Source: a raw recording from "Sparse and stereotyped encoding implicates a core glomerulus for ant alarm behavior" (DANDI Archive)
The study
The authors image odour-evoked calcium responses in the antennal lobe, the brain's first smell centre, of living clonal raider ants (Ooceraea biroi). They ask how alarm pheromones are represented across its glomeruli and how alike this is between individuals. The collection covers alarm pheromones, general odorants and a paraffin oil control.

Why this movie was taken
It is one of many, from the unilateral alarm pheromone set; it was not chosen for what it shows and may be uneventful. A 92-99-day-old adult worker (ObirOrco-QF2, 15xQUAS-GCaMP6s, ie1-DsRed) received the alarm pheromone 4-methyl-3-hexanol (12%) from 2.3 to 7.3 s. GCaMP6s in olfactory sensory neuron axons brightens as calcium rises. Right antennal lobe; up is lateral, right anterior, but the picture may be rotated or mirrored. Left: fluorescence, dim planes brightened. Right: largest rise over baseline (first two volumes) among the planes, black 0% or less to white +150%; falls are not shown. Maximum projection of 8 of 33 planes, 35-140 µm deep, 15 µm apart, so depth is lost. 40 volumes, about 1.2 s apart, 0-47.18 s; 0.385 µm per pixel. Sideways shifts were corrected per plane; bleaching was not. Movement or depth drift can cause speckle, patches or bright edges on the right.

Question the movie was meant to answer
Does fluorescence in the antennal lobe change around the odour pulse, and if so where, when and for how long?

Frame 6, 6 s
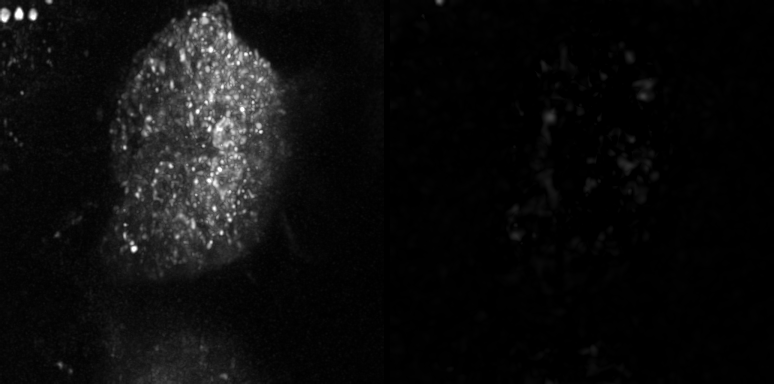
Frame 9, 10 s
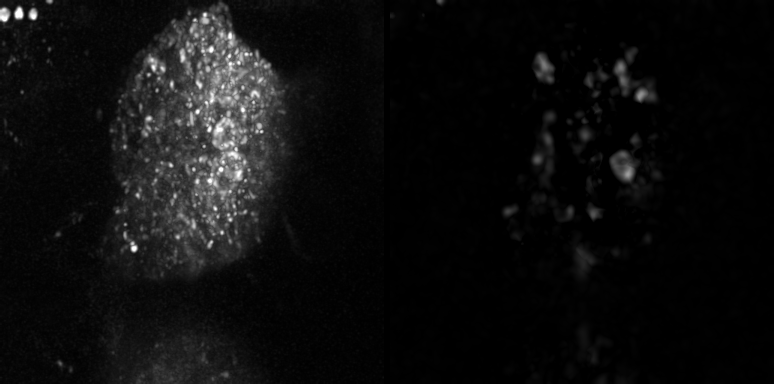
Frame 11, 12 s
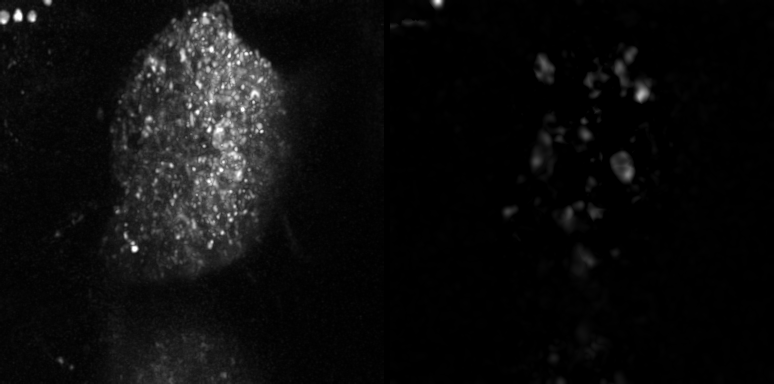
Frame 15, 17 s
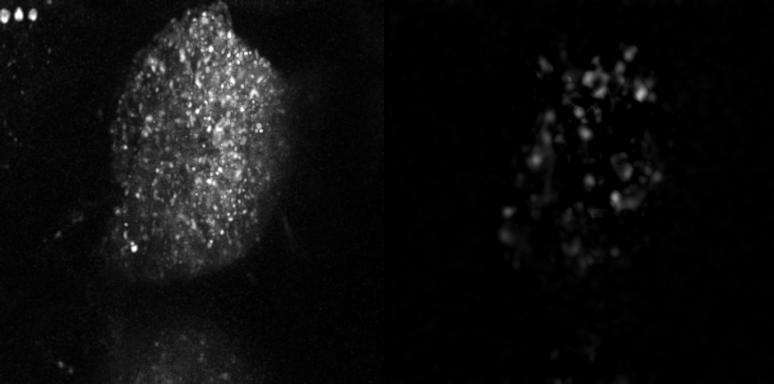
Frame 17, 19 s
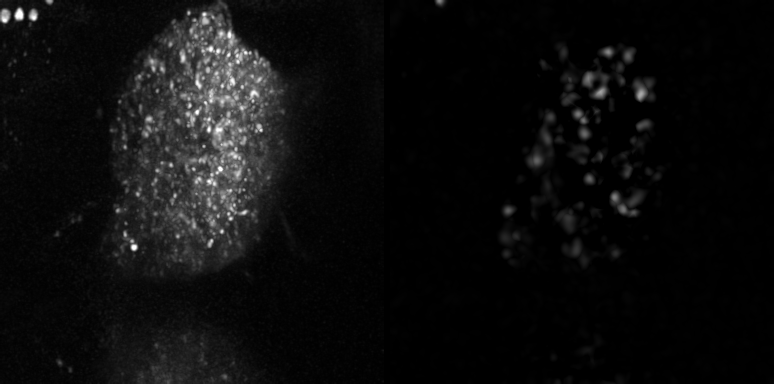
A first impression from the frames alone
Two compact glomeruli carry most of a sparse, reversible sensory response to 4-methyl-3-hexanol. Frames: both glomeruli become distinct at 7-8 s, reach about 40% over baseline at 10-11 s, and fall together to remnants by 19 s, while most of the lobe shows no comparable compact rise. Both also brighten in the fluorescence itself. Established: Orco neuron axons sharing a receptor usually converge on one glomerulus, so this reports receptor-selective input. Inference: very few receptor channels carry this alarm odour in a lobe of about 500 glomeruli. The ant's second trial, as noted, matches in position, but the anterior response is weaker there.

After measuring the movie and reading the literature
Few scent-map spots answer an ant alarm odour
Two small spots in one ant's smell centre light up briefly after an alarm odour, but they are not alone: about four spots return when the odour is given again, and sparse responses of this kind are what the source study's title already announces.

Two direct tests could not be run: no paraffin oil movie and no single planes were available. The picture is a maximum over 8 of 33 planes, so stacked glomeruli merge, and a depth shift could imitate a rise. The statements below are about one ant unless others are named.

An alarm odour was puffed at a worker while calcium was read from the endings of its smell neurons. The first reader saw two rounded glomeruli carry most of the response. Both spots exist. They pass 10% over baseline at frame 7, peak at 37% and 43% at frames 9-10, and are half gone by frame 15. They brighten in the fluorescence too, by 43% and 23% relative to the lobe.

The word 'most' fails. The pair holds 43-46% of the rise above 20% at frames 9-10 and exceeds half only at frame 8. An anterolateral cluster matches the anterior spot in summed rise. I then tested all 12 sizeable blobs in the second trial after a 10-pixel alignment. Four stand out from masks placed at random: anterolateral (rank 1.000), low medial (0.983), posterolateral (0.963) and anterior (0.943, narrowly below 0.95). The other eight do not. The reverse test, from trial 2 to trial 1, picks the same four places, 4 of 7. So the repeatable set is about twice the reader's pair.

Some measurements go against a clean reading. The best map shift between trials is 6 pixels from the registered one; narrow rings around both spots darken by 6.3% and 2.6%, as a small focus change could do; the anterolateral part AL1 gains only 7% in fluorescence in trial 1; and both of the reader's spots weaken in trial 2.

The response is odour-selective in this ant: 6-methyl-5-hepten-2-one leaves the sites flat and drives another spot with no shared pixels (1 of 1 trial). In 2 of 2 other ants 4-methyl-3-hexanol lights an anterolateral and an anterior spot in a similar layout, but 0 of 2 show a clear posterolateral partner; these were not registered.

After frame 14 speckle spreads. The late maps of the two trials do not agree (r 0.015, against 0.369 early), which fits drift better than recruitment. The lag of about 6 s after the listed onset is similar in the other movies with this odour.

Sensory input to a few glomeruli is my explanation, about 85%. Receptor identity is untested. The source title already states sparse and stereotyped encoding; its text is closed. The nearest paper I opened, PMC11265976, reports that a small fraction of about 500 glomeruli answers related alarm pheromones. What is left is another compound in one ant: expected, with the reader's count too narrow.

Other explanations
1. Depth shift or tissue movement making PL/ANT: for, no single-plane traces, rings around them fall 6.3% and 2.6%, and a maximum projection can turn a shift into a blob; against, reversible course, early trial maps agree at the registered shift (r 0.370, rank 0.984 of 1116 shifts; but the best shift is 6 px off, r 0.414), and the 6-methyl-5-hepten-2-one map does not (r -0.084). About 8% for the pair; about 75% for much of the later speckle (late maps r 0.015).
2. Air-puff or solvent response: against, sites flat in the same-ant 6-methyl-5-hepten-2-one trial. Paraffin oil, the direct test, not available. About 5%.
3. Broad weak response with a few standing out: for, 11-17 blobs above 20%; against, 8 of 12 blobs do not repeat clearly in trial 2, though a different focal depth could hide some. About 15%.
4. Weakening between trials as adaptation: not separable from the changed position, and AL1 does not weaken; trial order not known.

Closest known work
Nearest opened: PMC11265976 (passages). Same species, indicator and group; 4-methyl-3-heptanone and 4-methyl-3-heptanol activate only a small fraction of about 500 glomeruli (heptanone medians 4 young, 2 old), with six focal glomeruli PGb, PGa, G1-G4. Left as different here: another compound, 4-methyl-3-hexanol at 12%, in one ant (the paper used 3% and 48%); nothing new in principle.
PMC10334690 (not opened, unavailable): source study; sparse and stereotyped alarm coding in its title.
PMC9941220 (searched inside): alarm pheromone and behaviour of this ant; 4-methyl-3-hexanol matched only in a reference.
PMC2841603 (searched inside, no match): Camponotus calcium imaging of 11 aliphatic odorants, from its abstract.
PMC13733831 (searched inside, no match): developing ant olfactory system.

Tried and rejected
Unshifted pixel comparison between trials: rejected, since the lobe sits about 10 px lower in the other two files of this ant (template matching at five sites, r 0.50-0.67, runners-up 0.18-0.33). ANT as the glomerulus driven by 6-methyl-5-hepten-2-one: rejected, zero overlapping pixels, and that site is flat in the main movie (0.2%). The anterolateral part AL2 (252,94) as a reliable channel: rejected, high until f25 in trial 1 and flat in trial 2. Late speckle as recruitment of many glomeruli: rejected, the late maps of the two trials do not correlate. My earlier wording of 'at least three' sites rested on a site chosen with trial 2 in view; the unselected test in a check replaces it with 4 of 12. A check's registration step crashed and was replaced.

